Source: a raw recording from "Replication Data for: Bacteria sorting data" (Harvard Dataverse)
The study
A DLD device is a microfluidic pillar array that sorts particles by effective size. Group A Streptococcus is carried through device 1 of the paper. The species is non-motile, so movement is passive. Strain, flow rate and whether the bacteria were alive are not recorded.

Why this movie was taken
It is one of several short array clips in a collection that also covers two outlets and an outlet reservoir, made to document bacteria inside the device. Flow is left to right. The authors cropped it to about two pillar rows, in what is inferred to be the section with the first critical diameter. Large fixed circles are pillars; small moving objects are inferred to be bacteria or clusters. Top: unlabelled transmitted light (probably brightfield). Bottom: the same frames, lightly smoothed, with static background and pillar vibration subtracted; mid-grey means no change, dark and bright are optical contrast, and faint pillar outlines are artefacts. All 310 frames of the clip are shown. 40X according to the file name; pixel size, frame interval and duration unknown (outlet videos ran at 150-200 frames/s). No stimulus is recorded. JPEG compression and cropping limit detail.

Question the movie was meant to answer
What path do bacteria or clusters take relative to the pillar rows, and do their orientation or shape change along the way?

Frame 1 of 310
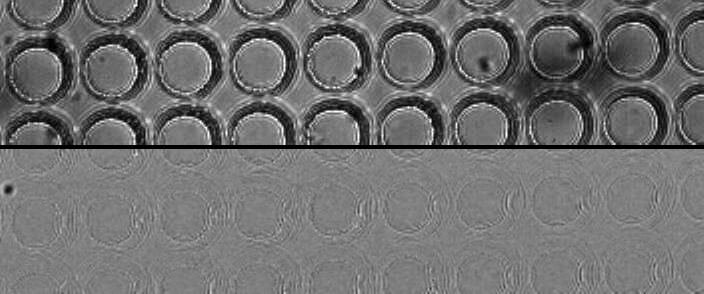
Group A Streptococcus is a non-motile coccus, known from other work to be roughly a micrometre or less across. It divides repeatedly across one axis, and daughters often stay joined by incompletely split septal wall, giving pairs and chains; chains can also clump. Here such cells are passive cargo in a pillar array whose rows climb slightly downstream relative to the flow. In DLD generally, a particle smaller than the critical diameter stays with its streamline and periodically slips between pillars across a row (zigzag mode), whereas a larger one is pushed out of the stream hugging each pillar and follows the tilted row (bump mode). For a chain, the effective size depends on how it is turned: aligned with flow it may act nearly as narrow as one coccus, while rotated or clumped it acts larger. The movie can therefore test whether path follows shape and orientation.

At this moment the array carries few travellers. One compact, dark object, probably a small cluster or short chain, is entering the lane above the central pillar row at the upstream end. At least three specks, barely above background, lie ahead of it in the same lane, the nearest less than one pillar spacing downstream; they could be single cocci, pairs, or bacteria out of focus. Individual cocci are not resolved, and one frame cannot reveal any object's mode. Dark material on several pillars disappears after background subtraction, so it is stationary: adhered bacteria or debris.

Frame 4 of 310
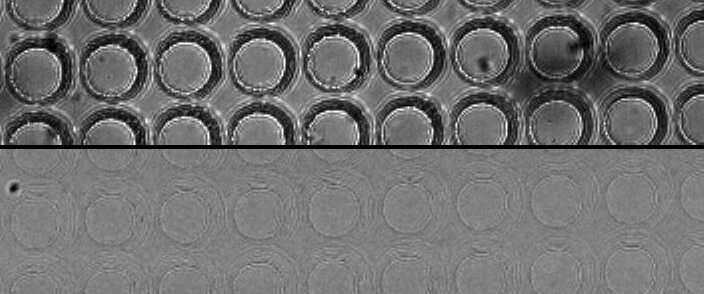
The bacterial cluster is being carried passively downstream and deflected around the upstream shoulder of the first pillar in the central row. It advances only a small fraction of one pillar spacing, rising slightly as it goes. That rise is steeper than the tilt of the row, so it mostly reflects flow bending around the pillar and does not yet show bump mode. One pillar is unlikely to settle the mode: the row climbs only about one spacing in 24, so even a small particle can pass many pillars before it slips behind one.

The outline changes from nearly round to perhaps slightly elongated, tilted along the direction of travel. A pair or short chain turning in the shear beside the pillar could produce this, since shear rotates elongated particles, but the change is close to the resolution limit and a small focus shift would look similar. The adhered material on the pillars stays put, so this flow is not dislodging it.

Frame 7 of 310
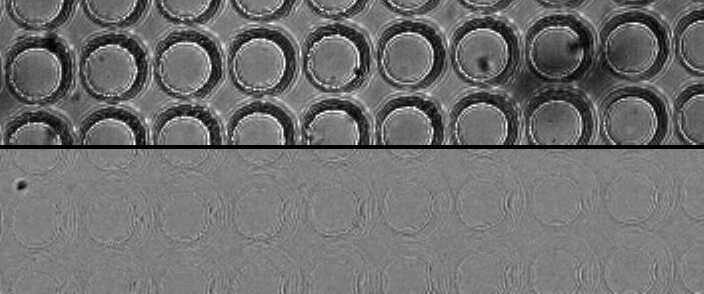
The cluster is still being carried round the upstream shoulder of the first central-row pillar, short of its crest. Its steps are already lengthening, by roughly 40% over these three frames, so it is beginning to accelerate as the passage narrows, with no pause that would suggest adhesion to the pillar. It still climbs more steeply than the pillar row, as expected when the stream squeezes into the gap, so its mode remains undecided.

The cluster stays slightly elongated, about 1.3 to 1.4 times as long as wide, along an axis tilted forward and away from the pillar. Over the interval that axis swings from about 50 degrees to about 35 degrees from the flow. This modestly favours a pair or short, uneven chain over a single round coccus: faster flow away from the pillar wall should turn such a particle into line with the stream. The swing is small and near the resolution limit, so a change in focal depth could still contribute.

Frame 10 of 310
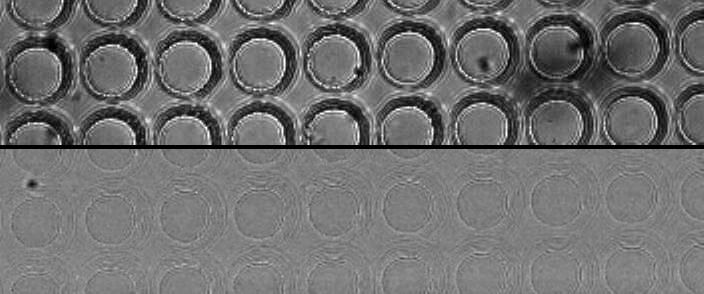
The flow is now drawing the bacterial cluster into the narrow gap above the first central-row pillar, and it speeds up as it nears the crest: each successive step is longer than the last. The same volume must pass through a smaller opening, so passive cargo accelerates without any change in the cell. Its climb is flattening as the stream turns parallel to the gap.

The cluster sits near mid-gap, not against the pillar. From mid-stream, neither mode predicts an immediate slip behind the row. If it follows its streamline, the row should gradually climb toward its path over many pillars and bring it closer to a pillar, where size would matter.

The forward tilt persists briefly while its axis swings closer to the flow, then the cluster looks more compact. A pair or short chain may be turning, either toward the flow or partly end-on, but one frame of change could equally be focus.

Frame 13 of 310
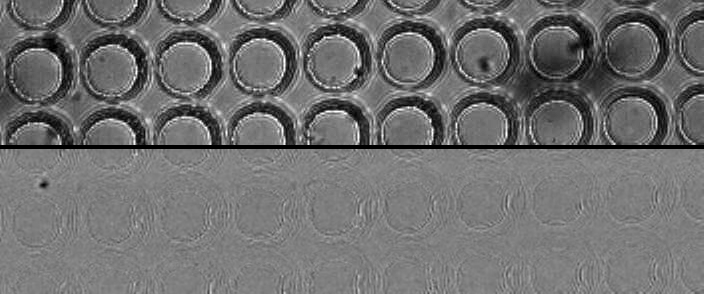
The flow has carried the bacterial cluster over the crest of the first central-row pillar, and it now travels through the narrowest part of the gap. It passes the crest early in the interval and then moves in nearly equal steps. The acceleration seen on approach has levelled off, as expected for passive cargo where the opening stops narrowing. Its path is almost flat because the climb forced by the upstream shoulder is spent and the descent behind the pillar has not begun. It stays near mid-gap, away from both pillars. The row's tilt is too slight over this short distance to tell bumping from simply following a streamline, so its mode remains open.

The cluster is compact around the crest, then slightly elongated again with its leading end tilted upward. This return of the earlier tilt weakens the idea of a lasting turn into line with the flow. A pair or short chain could be wobbling or rotating in depth, but focus variation fits equally well.

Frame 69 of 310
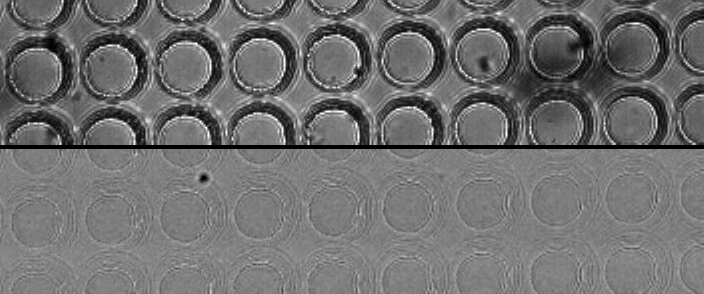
The flow has carried the bacterial cluster past the second central-row pillar and over the crest of the third, still in the same lane. It moves slowly in the wider space between pillars, about twice as fast at the crest, then slows as the passage reopens, as expected of passive cargo, and it shows no sign of sticking to a pillar. It has also caught up with a much fainter object travelling ahead of it in the same lane, closing to a fraction of a spacing by frame 50 and hiding it near the third pillar. That object needs over a third more time per pillar, so bacteria in one lane need not share a pace; it may be nearer the slow flow at the floor or roof.

The cluster has risen about as much as the row and still travels near mid-gap. That resembles bump mode, but streamlines in the gap also climb with the row until they come round to slip behind a pillar. With this slight tilt, such a slip from mid-gap should probably take about a dozen pillars, so mode stays undecided.

The cluster looks mostly compact, but it pales clearly while passing the first two crests and is dark again between pillars. This argues against a long, extended chain; a coccal pair or small clump remains plausible. Paling tied to the gaps may be optical, from the pillar edges or faster motion.

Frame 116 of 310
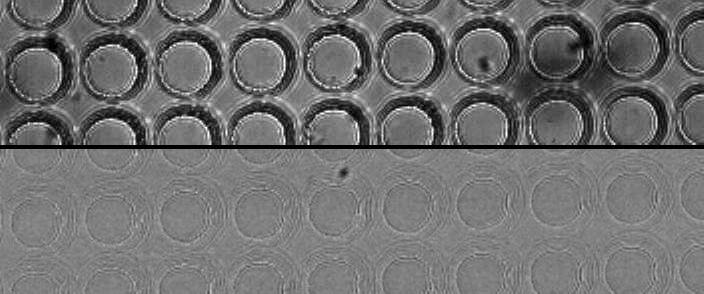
The flow has carried the bacterial cluster past the fourth central-row pillar and just beyond the crest of the fifth. On this last approach it becomes slightly longer and paler, with its leading end tilted away from the pillar: about 1.2 times as long as wide on entry, up to about 1.5 near the crest. A pair or small clump partly turning could do this. However, it paled at least as strongly in the first two gaps, so the loss of darkness recurs in narrow passages and need not mean a tumble. Refraction near the pillar edges or faster motion could cause it, and drift through focus remains possible. The modest lengthening alone is weak evidence for a turn.

The cluster roughly doubles its speed into the narrowing gap, as passive cargo should. Between the third and fourth pillars it overtakes the fainter object in its lane, and a speck of the same faintness then trails behind, apparently neither joined to the cluster nor swept along with it. The cluster has risen with the row and remains near mid-gap, without slipping behind a pillar, so its mode is still unresolved.

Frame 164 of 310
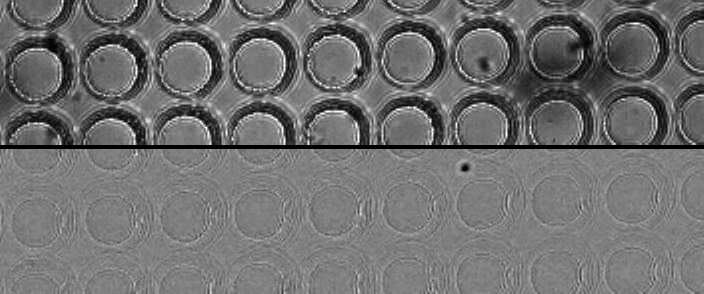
The bacterial cluster regained its compact, dark, haloed form within a few frames of leaving the fifth gap, by about frame 120, so the longer, paler outline there was brief. It pales again, more mildly, in the sixth gap. Dimming in gap after gap points mainly to the passage itself, through pillar-edge optics or faster motion, and argues against lost cells or one-way focus drift. Flow has now carried it past the sixth central-row pillar and onto the upstream shoulder of the seventh. Across the open space between them it stays only slightly elongated, about 1.2 to 1.3 to 1, but its long axis swings steadily from steep across the flow to about 30 degrees from it. This smooth turn, well away from the pillar edges, is better evidence of rotation in shear than the paling was, although the shape is near the resolution limit.

The cluster moves slowly through the open space, then climbs and begins to speed up as the passage narrows, as passive cargo should. It has risen about as much as the row and remains near mid-gap. With no slip behind a pillar so far, its path resembles bump mode, but a long zigzag period could still explain it. A fainter, slower object follows it in the same lane, and others, also faint, have begun to enter the lane below.

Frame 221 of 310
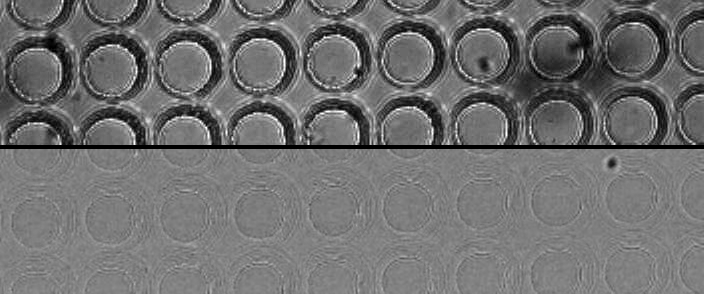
The flow has carried the bacterial cluster past the eighth central-row pillar and onto the upstream shoulder of the ninth, almost the same position it held at the seventh, which makes a fair comparison. It took about 29 frames per spacing here, slightly longer than the 27 between the first and third pillars and clearly longer than the 24 between the third and fourth. It never pauses, so adhesion is unlikely. The fainter object following in this lane also takes longer per spacing than it did upstream, so slower local flow is a plausible cause, though a change of depth cannot be excluded. The cluster has risen nearly as much as the row and still travels near mid-gap. With no slip behind a pillar from the first to the ninth, bumping remains possible, but so does a zigzag period longer than this view, which ends just downstream.

The cluster pales in the seventh and eighth gaps and darkens again in the open spaces, the same pattern as upstream. After the eighth pillar its outline is slightly elongated across the flow, then swings to a forward, upward tilt as it enters the next shoulder. A similar swing followed the sixth and seventh pillars, so a pair or small clump is probably turning slowly in the shear, but the elongation is too slight to prove it.

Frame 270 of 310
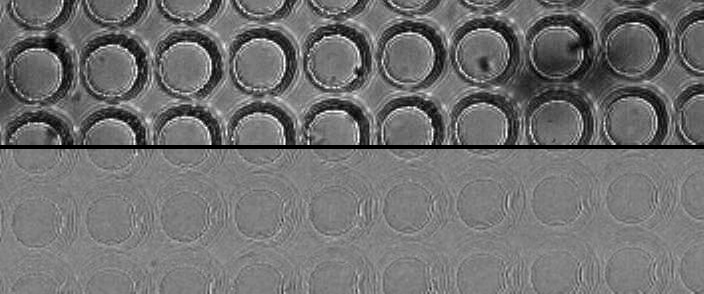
The flow has carried the bacterial cluster out of view near the tenth central-row pillar by about frame 260, so its track ends without a slip behind the row. Between leaving the ninth pillar's shoulder and its exit it rose about as much as the row. It paled strongly in the ninth gap, as in most earlier gaps, then became dark and compact again, with no clear tumble before the edge cut it off. Its path over about nine pillar spacings therefore resembles bump mode. It still does not prove it, because a small particle starting mid-gap could follow its streamline this far before zigzagging.

Fainter objects, probably bacterial, travel on without it. One still follows the cluster's lane. In the lane below the central row at least three are in transit, all upstream of the view's middle or near it. The most compact has already come past two pillars of the row beneath and now nears the upstream shoulder of its third. They are weak, but they advance steadily over many frames, unlike noise. Each could be a single coccus or pair, or a cluster out of focus. The compact one rides slightly to the lower-row side of mid-gap, a little closer to its row than the cluster was to its own.

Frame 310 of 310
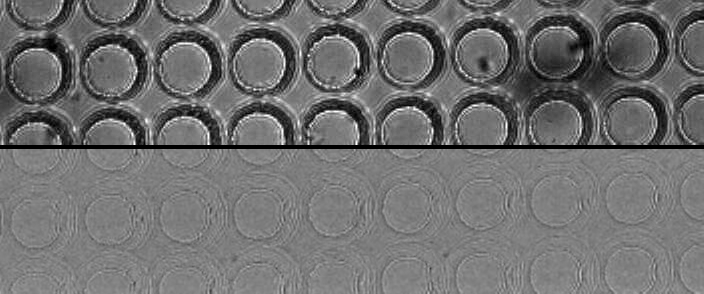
The flow carries the compact faint object past the third pillar of the lower row and onto the upstream shoulder of the fourth. This sustained travel confirms a suspended particle, probably bacterial. In the open space it moves slowly and almost level, then climbs as the stream bends around the fourth pillar, as passive cargo should. It takes 35 to 40 frames per pillar spacing, against roughly 27 for the first cluster. Another faint object farther down the same lane, riding at about the same distance from the row, needs only about 27. Distance from the pillars therefore does not explain the difference; slow flow near the channel floor or roof probably does, and could also put an object out of focus.

At matching positions before the two pillars, the slower object has risen about as much as the row. It did not slip behind the third pillar, and its faster neighbour likewise keeps its place above the row. In the upper lane the faint object that trailed the cluster passes the ninth pillar without slipping. These objects are too weak to read shape or orientation. The clip thus shows bump-like paths for several objects, bright and faint, without proving that shape determined any of them.

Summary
Group A Streptococcus cannot swim, so flow alone carries it through this pillar array. One compact, dark cluster, probably a pair or small clump, travels above the central row. It rounds the first pillar by frame 13, passes the third by 69, the fifth by 116 and reaches the ninth by 221. It leaves view at about frame 260. It speeds up in each narrowing gap and slows as the space reopens, taking 24 to 31 frames per pillar spacing (average 27), slowest near the downstream end, with no sign of sticking. Its height above each pillar stays nearly constant, so it rises with the tilted row and never slips behind it. It pales in most gaps, including the fifth, and darkens again in the open. It is not alone: at least three fainter objects, probably bacterial, are in its lane from the start, and it overtakes one between the third and fourth pillars. At least three more travel the lane below from about frame 142 to the end. Material on the pillars remains in place throughout. Real times are unknown.

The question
The movie answers the path part fairly well and the shape part weakly. Frames 10, 69 and 221 show the cluster following the row near mid-gap for about eight pillar spacings. The row climbs about one spacing in 24, so a small particle starting mid-gap could also travel this far before slipping. However, the cluster shifted toward its row by only about a twentieth of the gap, where a simple streamline estimate, assuming level mean flow, gives roughly a fifth. This favours bumping without proving it. By a standard formula the critical diameter here would be about 0.3 of the gap (Dc = 1.4Gε^0.48, PMC12450229); the cluster's dark core spans about half, though blur inflates it. The faint objects that can be followed over several pillars also keep their place above a row, so path does not visibly separate them from the cluster. The cluster's outline is only 1.1 to 1.5 times as long as wide. Its axis swings slowly between pillars, for example over frames 145–163 and 205–221, consistent with slow rotation. The paling around 116 recurs in other gaps and is not good evidence of a tumble. No path change accompanies either.

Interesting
In another clip of the same field, a clearly elongated chain (about twice as long as wide) makes about half a turn per pillar over the first six spacings and also pales in the gaps. A real tumble is therefore visible in this setup, and the cluster here is much rounder. I am fairly confident of that contrast, less so that the cluster rotates. Faster, higher-magnification imaging with membrane-stained chains of known length would test it.

Two objects in the lower lane ride at the same distance from the row, yet one takes 35 to 40 frames per spacing and the other about 27. The difference is sure for these tracks; that the slow one lies near the floor or roof is a guess. Tracking depth with holography or a focus stack, beside beads of known size, would test it.

The cluster and the slow object in its lane both take longer per spacing toward the downstream end, where dark deposits sit on the pillars. Deposits that narrow a gap could slow the lane, but depth drift could too. They could be adhered streptococci, early biofilm or debris. DNA and anti-streptococcal staining, with tracer beads in clean and fouled lanes, would separate these.

